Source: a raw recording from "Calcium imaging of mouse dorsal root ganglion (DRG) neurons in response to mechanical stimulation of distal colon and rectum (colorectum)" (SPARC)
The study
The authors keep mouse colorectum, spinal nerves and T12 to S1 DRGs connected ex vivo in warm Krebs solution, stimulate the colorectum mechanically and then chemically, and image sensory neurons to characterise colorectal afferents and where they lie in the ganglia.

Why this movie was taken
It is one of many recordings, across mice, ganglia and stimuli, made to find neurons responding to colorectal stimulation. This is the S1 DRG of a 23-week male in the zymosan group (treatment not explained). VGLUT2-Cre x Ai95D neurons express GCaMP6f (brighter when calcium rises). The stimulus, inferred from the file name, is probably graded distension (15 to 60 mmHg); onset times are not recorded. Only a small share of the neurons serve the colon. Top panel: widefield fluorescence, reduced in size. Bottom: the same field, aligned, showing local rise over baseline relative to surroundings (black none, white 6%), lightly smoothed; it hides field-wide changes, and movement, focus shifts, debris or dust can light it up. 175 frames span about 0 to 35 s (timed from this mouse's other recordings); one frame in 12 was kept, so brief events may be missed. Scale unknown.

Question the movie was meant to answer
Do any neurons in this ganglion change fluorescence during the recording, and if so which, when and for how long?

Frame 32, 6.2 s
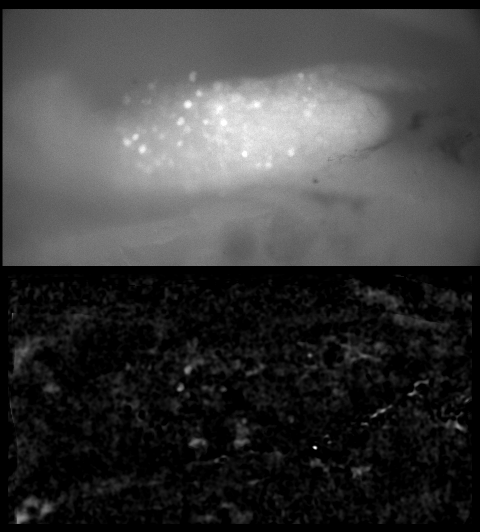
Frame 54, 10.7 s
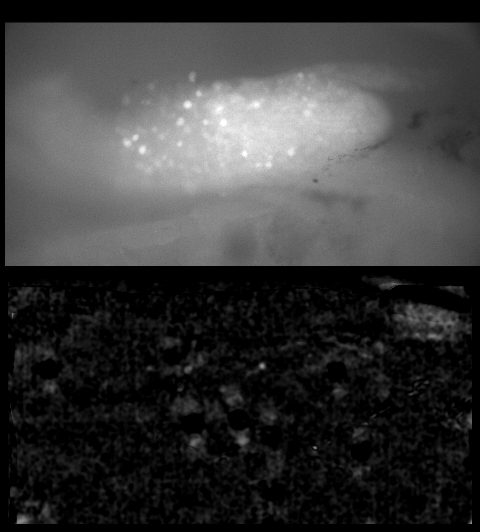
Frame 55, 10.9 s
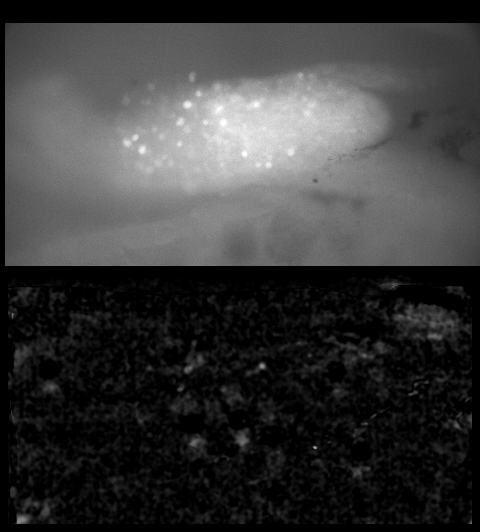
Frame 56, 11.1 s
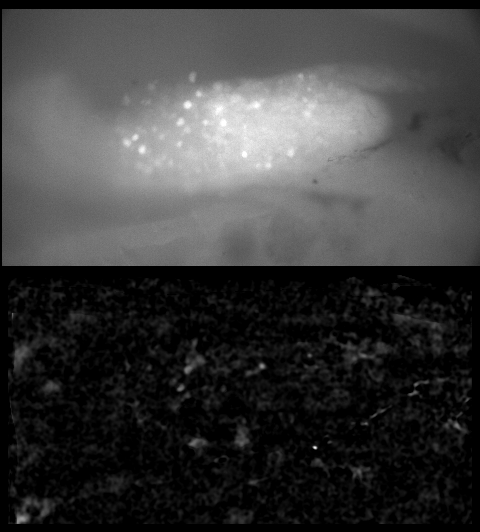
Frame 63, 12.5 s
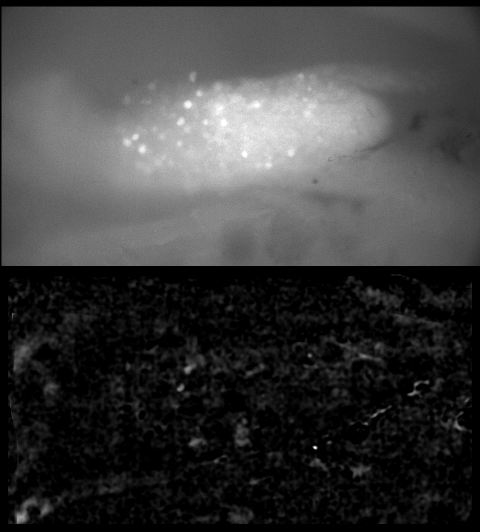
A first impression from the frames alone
One S1 neuron fires with the slow ramp of the first, smallest pull, fades during the hold, and never fires again. Seen: the compact GCaMP6f signal appears from 6.2 s and grows as the first displacement ramps up (about 6.0 to 7.8 s). It peaks near 10% at 8 to 8.5 s and is fading by 9.9 s, with the tissue still held until about 10.9 s. It is gone by 12.5 s and absent in three larger pulls. Its slow rise over about 2 s suggests a spike train rather than one spike. The first pull ramps more slowly than the later ones, so a cell tuned to slow stretch, or one that fatigues, could give this pattern. Most mechanosensitive colonic afferents would be expected to fire again at stronger steps. The earlier summary reports a spot at the same place in a fluid-flow recording before any movement, which favours spontaneous bursting. Slow spontaneous bursts in a zymosan-group ganglion would themselves be of interest.

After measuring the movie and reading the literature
A nerve cell bursts regardless of gut stretch
One sensory nerve cell lit up just as the mouse gut was first stretched, but the same cell also lit up four seconds before any movement in a second recording, and probably at unrelated moments in two more, so it was most likely firing on its own.

What could not be tested comes first: valve times, full-rate traces, recording order and nerve block are not available, so movement stands in for the stimulus, and neither spiking nor cause is shown.

A small neuron at the upper margin of this sacral ganglion does brighten as the first, weakest pull begins. In the raw fluorescence, re-registered and divided by its surroundings, it is flat for 6 s, leaves baseline one frame after the tissue moves, climbs to +9.8% at 8.0 s, and decays with a time constant of 1.8 s, starting while the pull is held. It stays silent in all three larger pulls, when the soma beside it keeps 94-99% of its contrast. No control site of 389 changes as much, even at its own best moment. The observation stands; about 2% of signal remains at 12 s.

The link to the pull is weak. In the shear-flow recording at the same focal plane, the same spot rises by 10% starting at 1.4 s, nearly four seconds before the tissue moves; again no control matches it. So 2 of 2 sharp recordings show a burst, and only one follows a stimulus.

Two recordings at a blurred plane give probable repeats. In the second distension movie the spot ignores the onsets of the first three pulls and rises at about 23 s, midway through the third hold. In the second shear movie it rises at about 34.6 s, seven seconds after flow stops, in the last frames only. These are weaker. With movement frames included, 29 and 17 of 389 controls rise as much; with movement removed, none does, but I chose that filter afterwards. The distension event does not decay cleanly, and a deeper neighbouring cell is possible. One onset match among four random bursts would occur 21% of the time.

The simplest account is a neuron firing slow bursts on its own, one of which coincided with the first pull; I put this near 75%. A cell tuned to slow stretch, or one that fatigues, is less likely, because a first pull as slow evoked nothing in the other distension movie. That null holds only if the blurred spot is the same cell. A spontaneous cell that movement can also trigger is not excluded.

A zymosan effect cannot be judged: one saline-group ganglion also has cells active from its first frames. Spontaneous calcium activity in sensory ganglia is known (PMC11017743); what is left as new is a single sacral example. The methods paper sorts neurons by evoked responses and does not mention such bursts in what I read. The practical message is modest: in a single trial, a spontaneous burst can pass for an evoked response.

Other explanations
1) Slow-stretch-tuned or fatiguing distension afferent (about 12%): for it, onset within one frame of movement and the slow first ramp; against, no response to pull 1 in Lyr2_2d, whose first ramp is as slow or slower (mean -0.19%, 3-frame maximum 0.05%; 0 of 3 pulls answered at onset), and the Lyr1 burst before movement. The Lyr2 null counts only if the blurred spot there is this cell. 2) Spontaneously active cell whose bursts movement can also trigger (about 10%): two to four events cannot exclude it. 3) Focus, motion or neighbour's edge: under 2% for the main and Lyr1 events; for the two Lyr2 events perhaps 10-15%. 4) Recording-start or light-triggered firing: unlikely, onsets differ (1.4, 6.2, 23, 34.6 s). 5) Zymosan-specific firing: not testable; 1 saline-group T13 movie also shows cells active from its first frames and at scattered times.

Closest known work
Nearest: PMC11017743 (opened, passages): in vivo GCaMP6s imaging of spontaneous transients in L4 DRG neurons in inflammation, silenced by lidocaine, with some predicted-active neurons in controls (7.9% in saline controls of the arthritis model). Same: calcium transients in DRG somata without stimulus. Differs: L4, in vivo, many cells. Left as new: only one example in a sacral ganglion attached to the colorectum. PMC6513768 (opened): same ex vivo approach, 8.3% of 791 colorectal afferents in S1, sorted by evoked responses; no spontaneous bursts in the passages read. PMC3791392 (opened, passages): ongoing transients in colonic spinal afferent endings during maintained stretch; stretch-dependent and at endings. PMC7991386 (opened): methods paper. PMC6625980, PMC6529466 (abstracts only): DRG activity in awake mice; spontaneous DRG activity after nerve injury.

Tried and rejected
First trace was 8 px off because the lower panel starts at row 266; it showed nothing and was discarded. Supplied alignment fails in Lyr2_2d (shift clipped at 50 px) and Lyr2 shear, giving false -8 to -12% swings; re-registration removed them. In pull 4 of Lyr2_2d my shift search hit its 12 px limit (correlation down to 0.63), so that stretch is unreliable. The first control test used windows chosen at the site's own peak, which favours it; the blind version weakened the two Lyr2 events, and a still-frames version restored them. In a whole-field map of Lyr2 shear, one point outside the dense ganglion (x 391, y 129) exceeds the spot (4.2 against 3.5). Literature searches found no such report; openly licensed papers only. Processing: the traces come from the raw upper panel, not the rise-over-baseline panel, so that panel's smoothing did not make the events. Keeping one frame in 12 blurs onset to about 0.2 s and can hide brief spikes, but cannot create a burst seen over 20 or more kept frames (main, Lyr1); the 2-3 frame Lyr2 shear event is less safe.

